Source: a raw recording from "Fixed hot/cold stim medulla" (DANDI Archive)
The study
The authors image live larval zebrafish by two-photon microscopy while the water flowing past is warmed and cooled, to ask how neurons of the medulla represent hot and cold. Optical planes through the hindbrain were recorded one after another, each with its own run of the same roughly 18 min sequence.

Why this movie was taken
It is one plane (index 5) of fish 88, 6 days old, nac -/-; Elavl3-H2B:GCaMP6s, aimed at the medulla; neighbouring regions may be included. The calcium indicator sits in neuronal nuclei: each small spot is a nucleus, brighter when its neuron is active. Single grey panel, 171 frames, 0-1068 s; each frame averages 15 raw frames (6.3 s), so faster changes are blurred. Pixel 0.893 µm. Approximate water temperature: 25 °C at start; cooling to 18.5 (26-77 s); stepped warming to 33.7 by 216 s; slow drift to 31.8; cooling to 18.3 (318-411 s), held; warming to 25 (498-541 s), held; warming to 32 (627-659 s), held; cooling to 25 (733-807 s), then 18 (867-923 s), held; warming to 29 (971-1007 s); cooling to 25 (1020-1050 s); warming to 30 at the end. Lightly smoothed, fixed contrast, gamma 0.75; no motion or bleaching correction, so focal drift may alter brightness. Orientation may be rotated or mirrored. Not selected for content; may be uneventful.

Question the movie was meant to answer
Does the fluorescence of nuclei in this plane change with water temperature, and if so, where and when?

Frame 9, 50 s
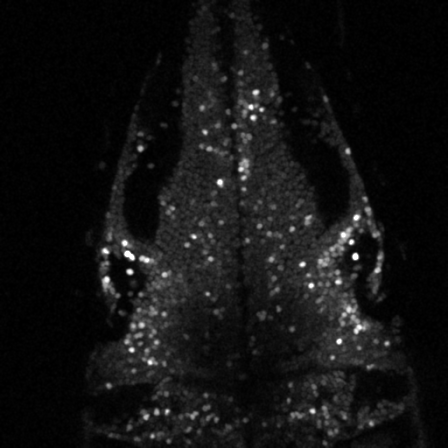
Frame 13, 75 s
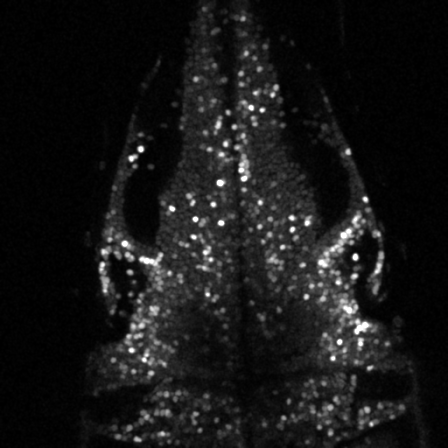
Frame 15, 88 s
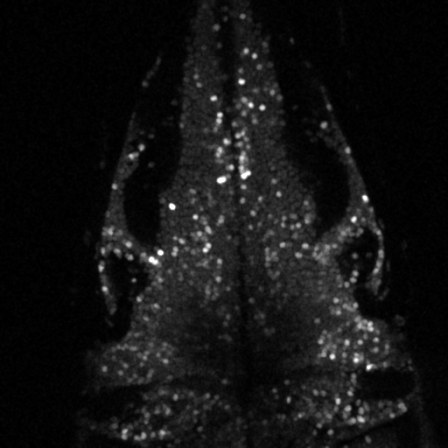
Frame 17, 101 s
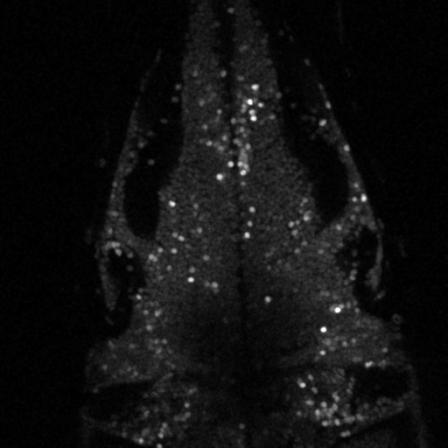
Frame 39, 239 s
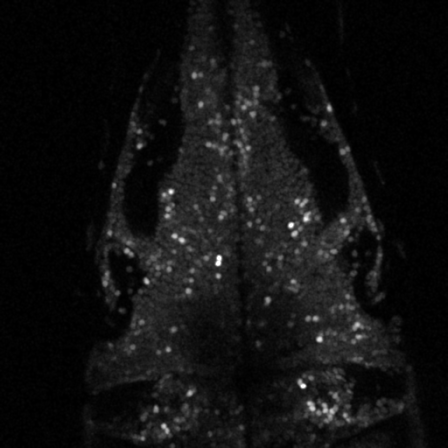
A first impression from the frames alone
Cold activity shifts along each lateral strip, from its outer to its inner end. Within the strip, the outer neurons lead each cold response and the inner end joins late and lasts longest. In the close-ups the outer cells dominate at 50-57, 364, 792 and 880-898 s. The inner end becomes the brightest part by 396-427 and 911-917 s and outlasts the rest at 446-452 and 942-955 s. The notes describe lateral-before-medial recruitment and persistent inner-end cells, but not a graded order within one strip. It could be a spatial map of cold threshold, adaptation time constant or skin position, or relay along a local chain. In other work, zebrafish hindbrain neurons are arranged in stripes and layers by transmitter type and age, so an ordered gradient of response dynamics is plausible. I am fairly confident of the order, but not of its cause.

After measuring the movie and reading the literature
Early and late cold cells share one strip
In strips of nerve cells beside a young zebrafish's hindbrain, each cell tends to respond early or late to similar coolings, but early and late cells are largely intermixed, so the apparent sweep from the outer to the inner end is not a reliable ordered map.

Two bands of tightly packed neurons run from the skin to the edge of the hindbrain beside a dark pocket, and both respond strongly to cooling. The first reader saw activity pass along each band from its outer to its inner end and suggested a map of threshold, adaptation or skin position, or a relay.

First, what could not be tested. No movie cools one patch of skin, holds several fixed temperatures, or marks the strip's cell type, so the causes proposed are untested. Most strip nuclei reach the display ceiling in this movie, so their exact half-times are distorted.

The impression has a real source. The brightest part of the strip moves inward in 4 of 6 strip-coolings here, all three on the left and one on the right, but in only 2 of 18 in plane 8, plane 12 and another fish. The outer end does not lead: on the right the middle third leads in all three coolings, and on the left only in the first. Over the whole strip, onset is unrelated to position in 6 of 6 tests here, and the pooled relation is not significant in any of the six other strips. The same measure does recover the hindbrain's lateral-to-medial order, but a gradient of 20 s could be missed.

Several results lean the other way. Left-side cells near the inner end tend to switch off later, in every axis setting tried. With the outer cap left out, onset rises inward on the right in the second cooling (significant in 3 of 6 settings) and on the left in the first (4 of 6). Right inner cells are later than mid-strip cells (p=0.004; left p=0.06), but not in the six other strips. These subsets were chosen after looking and are uncorrected, so they leave open a local grouping in this depth.

The strongest result is that lateness belongs to the cell. Between the first and third coolings, which follow similar ramps, it agrees in 8 of 8 strips (rank correlation 0.60-0.86; 7 of 8 with p<0.01), also with brightness removed. With the slower second cooling agreement is weaker: 5 of 8 strips are significant against the third and 2 of 8 against the first. Neighbours are alike in 1 of 8 strips. Largely intermixed cells with different cold sensitivity or adaptation fit this best; that is inference.

Each frame averages 6.3 s of one optical plane, with no depth projection. Averaging cannot by itself create repeated delays of tens of seconds, though it blurs the short first cooling; clipping, slow nuclear calcium and focal drift can exaggerate inner-end persistence.

The record does not report this and no source paper was found. The nearest paper opened, PMC3198387, concerns chemical responses in rat. 'Not real' refers to the graded outer-to-inner order as stated.

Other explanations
1. Two populations meeting at the brain edge, early mid-strip and late inner end, in this depth only. For: right p=0.004, left p=0.06. Against: absent in 6 of 6 other strips (p 0.16-0.96); chosen after looking. About 18%.
2. True graded map in this plane, from mid-strip inward or in offset only. For: left offsets, right cold 2 with the cap excluded; poor power below 30 s. Against: depends on axis and on cooling; not in other planes or fish. About 10%.
3. Local relay chain. Differences of tens of seconds are too long for simple synaptic relay (established knowledge). About 1%.
4. Display clipping, slow nuclear calcium decay and focal drift as the main cause. For: up to 89% of inner-third nuclei clip on the right and 67% on the left; whole-frame shift changes by 1.5 px between early and late cold 2. Against: clipping makes half-rise earlier, not later; cell-specific lateness survives removing brightness. About 6% as main cause, likely contributor to persistence.

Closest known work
Nearest opened: PMC3198387 (passages), voltage-dye imaging of rat trigeminal ganglion. Same: patterned timing and position within a sensory ganglion, attributed to somatotopy plus each cell's receptors. Differs: rat, chemical stimuli, population signals, no cooling.
PMC5106201 (passages): mouse dorsal root ganglion GCaMP with modality-specific cold cells; noxious 0 C, no timing-by-position test seen.
PMC12633415 (passages): zebrafish trigeminal trpa1b cells imaged with GCaMP6s; chemicals and noxious heat, no cooling ramp seen.
PMC13171105 (passages): cold-selective spinal projection cells in mouse; no positional timing seen.
PMC3792369 (abstract only): chemical response patterns and latencies in rat trigeminal ganglion.
Left as new: only that each cell's lateness in slow cooling is consistent between similar ramps in these larval strips, a modest, expected property that I did not find in print.

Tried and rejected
First segmentation (11 and 18 nuclei): left cold 3 onset rho 0.76 (p=0.01) and cold 1 offset 0.68 (p=0.04), for the claim; onset trend lost with denser activity-based segmentation and peaks limited to the cold period. A check still gave left cold 2 offset rho 0.43, p=0.026. Its n 1-12 unclipped nuclei showed no significant trend. Local patch registration needed at most 0.5 px, so it was not used in the tests. Earlier draft text assigning the 0.76 and 0.84 lateness correlations to coolings 2 vs 3 was wrong: they are 1 vs 3, and 2 vs 3 gives 0.37 and 0.48. Axis width and start were varied, and this weakened the onset null as reported. Not run: half-times on unclipped raw data, true 3-D focus correction, and measurement of fish 71.

